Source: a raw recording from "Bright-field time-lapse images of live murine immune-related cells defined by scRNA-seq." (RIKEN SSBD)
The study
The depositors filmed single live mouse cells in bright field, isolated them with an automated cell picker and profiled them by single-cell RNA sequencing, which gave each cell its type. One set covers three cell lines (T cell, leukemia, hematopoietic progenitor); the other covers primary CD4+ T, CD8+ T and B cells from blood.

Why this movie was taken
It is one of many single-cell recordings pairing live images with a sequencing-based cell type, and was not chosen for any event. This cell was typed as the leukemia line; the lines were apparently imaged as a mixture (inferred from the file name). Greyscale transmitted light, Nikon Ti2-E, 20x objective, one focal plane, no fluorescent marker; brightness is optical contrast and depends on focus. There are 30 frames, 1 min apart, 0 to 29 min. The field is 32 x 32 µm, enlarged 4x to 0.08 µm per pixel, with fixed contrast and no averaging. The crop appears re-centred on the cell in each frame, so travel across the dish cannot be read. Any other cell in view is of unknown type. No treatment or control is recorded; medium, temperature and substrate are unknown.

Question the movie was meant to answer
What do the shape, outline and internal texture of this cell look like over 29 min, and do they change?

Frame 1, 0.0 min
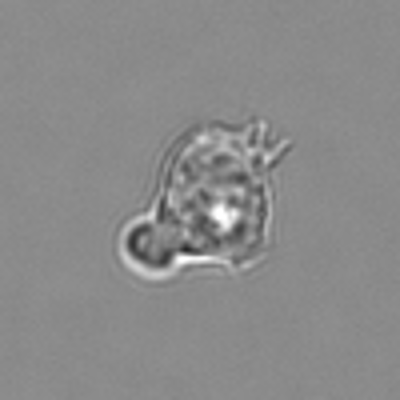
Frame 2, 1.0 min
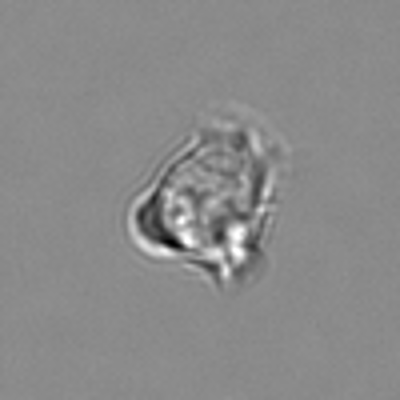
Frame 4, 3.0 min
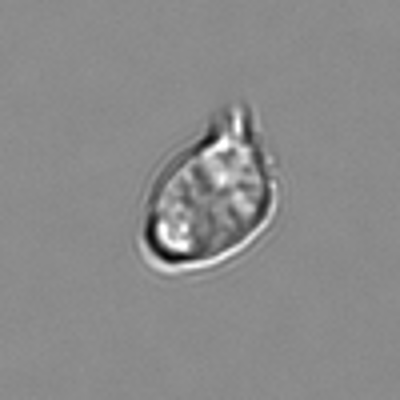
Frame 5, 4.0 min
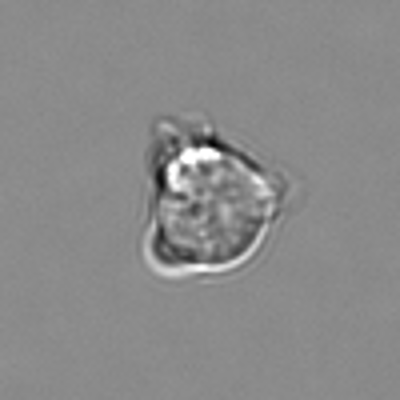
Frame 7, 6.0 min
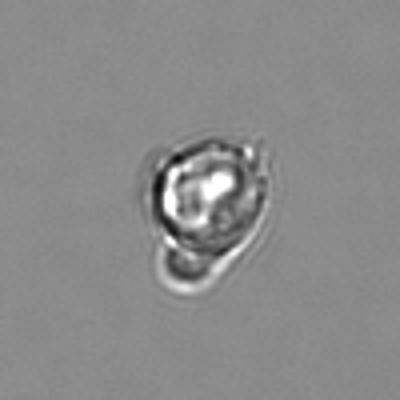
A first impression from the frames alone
One front-rear axis may survive repeated rounding, swinging slowly within about half a circle. In the frames, spikes, folds and veils fall mostly within one half of the field for all 29 min. They swing from one diagonal (0 min) through perpendicular (3-5 min), back past the start (10-18 min), out the other way (19-23 min) and partly back (27-29 min). The smooth or knobbed pole lies mostly in the opposite half. Exceptions are the side point at 1 min, the crescent at 13 min and the second lobe at 29 min. Because the crop is re-centred but apparently not rotated, direction may still be readable although travel is not. The notes treat 21-27 min as the longest polarity, whereas the ordered sheets suggest that a bias persists through the compact states at 6, 13 and 16-17 min. By inference, a polarity memory (a rear myosin pool, centrosome position, an adhesion or an external cue) outlasts single protrusions. Leukocytes are known to keep a rear while their fronts turn over, but the slow back-and-forth swing is not explained by the background. The abrupt change between 18 and 19 min is the weakest link, since rolling or true repolarisation could both cause it.

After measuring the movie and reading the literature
A crawling leukemia cell keeps one front-rear axis
In one mouse leukemia cell filmed for half an hour, the spiky end and the smooth knobbed end stay opposite each other, and travel recovered from the faint background suggests that the spiky end is the front of an ordinary crawling cell that changes heading, rather than a cell swinging back and forth around a stored direction.

What cannot be tested comes first. There is no marker, cue control or uncropped field, so nothing here shows a cause. The axis does not significantly predict coming travel in any of three cells, and complete loss of both poles happened once.

The visible pattern is real in this one cell. In scrambled, rotated frames the spiky margin was scorable in 27 of 30 and the smooth pole in 28. They lay more than 90 degrees apart in 26 of 26 frames, and every scored direction fell within 90 degrees of its own mean. Re-scoring agreed to about 5 degrees and an automatic texture angle to 12. I had seen the movie, so this is semi-blind.

Travel, thought unreadable, can be recovered. Faint background texture registers by translation alone, with all closures consistent, so cropping did not rotate the cell. Re-centring and fourfold enlargement therefore cannot create the axis. A single focal plane can hide a pole, and may have done so at 13 min. The texture could belong to dish or camera, so stage drift is not fully excluded.

The cell moved a net 26.6 um. Travel over the preceding three minutes pointed toward the spikes in 21 of 24 frames. In three blocks, chosen afterwards, travel and spikes agreed: 67 and 71, 5 and 16, 124 and 108 degrees. The spiky end is thus probably the front and the knob a uropod-like rear; the molecular identity is untested.

The 'slow swing' looks more like three headings with turns. The largest, at 18-19 min, came with nearly 11 um of leftward travel in two minutes; rolling is not ruled out. Confinement beyond a random walk passed 1 of 4 uncorrected tests. Survival through rounding rests on one frame: the spiky pole returned within 5 degrees, but the smooth one shifted 30, more than usual. Correlation exceeded shuffles only to 3 min for the spiky pole.

Opposed poles appear in 2 of 5 other movies, both leukemia cells. Preceding-minute travel is toward the ruffles in both, clearly in plate15_22 and weakly in plate3_4, where registration closes in 21 of 28 cases. Spiky-pole persistence is weak there: lag 1 only in plate15_22 and not significant in plate3_4. The blind-scored progenitor cell plate7_30 has no spiky pole in 15 of 15 frames. Mean directions differ between cells, against a shared optical bias.

Lasting leukocyte rears with turning fronts and occasional reversal are established, nearest in PMC8595366, also PMC2808253 and PMC7010256. Nothing biological remains as new; the useful by-product is the recovered travel.

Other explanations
1. Polarity memory surviving full rounding: about 7%. The test needs repeated complete loss of both poles; there is 1 event. After it the spiky pole returned within 5 deg (closer than the usual 2-min change of 31), but the smooth pole moved 30 deg (further than its usual 19). One event cannot decide.
2. Confined or oscillating swing beyond a random walk of angle: about 7%. Spiky range 154 deg against median 256 (p=0.03); smooth 151 against 218 (p=0.11); resultants p=0.18 and 0.31. 1 of 4 uncorrected tests in one cell.
3. External cue, gradient or flow sets the axis: about 10%, not testable here. The mostly round plate10_43 cell shows background shifts of about 15-45 px/min for 16 min, then near none, so flow or stage motion can occur on this plate. Spikes as trailing tethers is contradicted by the preceding travel in this cell.
4. Rolling at 18-19 min: about 10%. Travel near one cell diameter would also suit a half roll; a protrusion on the left at 19 min favours repolarisation. One-minute sampling cannot settle it.
5. Stage drift posing as migration: about 8%. Travel turning with the spiky pole in three blocks argues against it; no fixed neighbour is in view to test it.
6. Shared optical bias: under 5%. Mean spiky directions in three cells are +65, -55 and -149 deg. The rim cue alone is biased in the round cell (resultant 0.96).
7. Rotated crops: excluded.

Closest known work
Nearest opened: PMC8595366. HL60 neutrophil-like cells keep front-rear polarity because a myosin II-rich rear resists new inputs; weakly polarized cells reverse. Same: lasting rear, occasional repolarisation. Differs: channels, optogenetics, molecular readout. It also describes directional memory after attractant is removed and returned, citing Prentice-Mott 2016 (PMC4747767: tried at a check, unavailable, not read).
PMC2808253 (opened): a stable uropod sets the T cell migration axis and is lost with nocodazole. Differs: perturbation.
PMC7010256 (opened): human chronic lymphocytic leukemia cells spontaneously form leading edge and uropod; some spherical cells keep polarized CD50/CXCR4. Differs: no angle series.
PMC10553818 (opened): HL-60 cells turn continuously to lateral inputs, back insensitive. Differs: induced turns.
PMC6705860 (opened): microglia zigzag with turn memory. Differs: spread cells.
PMC2276041 (opened): review of amoeboid T cell migration and uropod. Differs: 3-D collagen.
PMC4197085 (not opened, abstract only): leukocyte polarity and centrosome repositioning.
Left as new: nothing biological; only that travel can be recovered from these re-centred crops.

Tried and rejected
Mask top-hat for spikes: outline noise. Rim brightness as smooth-pole proxy: partly optical, no agreement with scoring in plate3_4 (p=0.32) and fixed in a round cell. Shuffle tests as evidence of memory: any slowly changing angle passes, so random-walk surrogates were used. Rayleigh p values: invalid because frames are serially correlated. plate3_4 travel: 21/28 closures only, so weak. My first guess from plate3_4 stills, that spikes are a trailing uropod, is contradicted by travel in the main cell. plate10_43 early registration has low peaks, so its shift is not interpreted further. My earlier wording that the post-rounding angle was no closer than drift was wrong for the spiky pole and is corrected here.

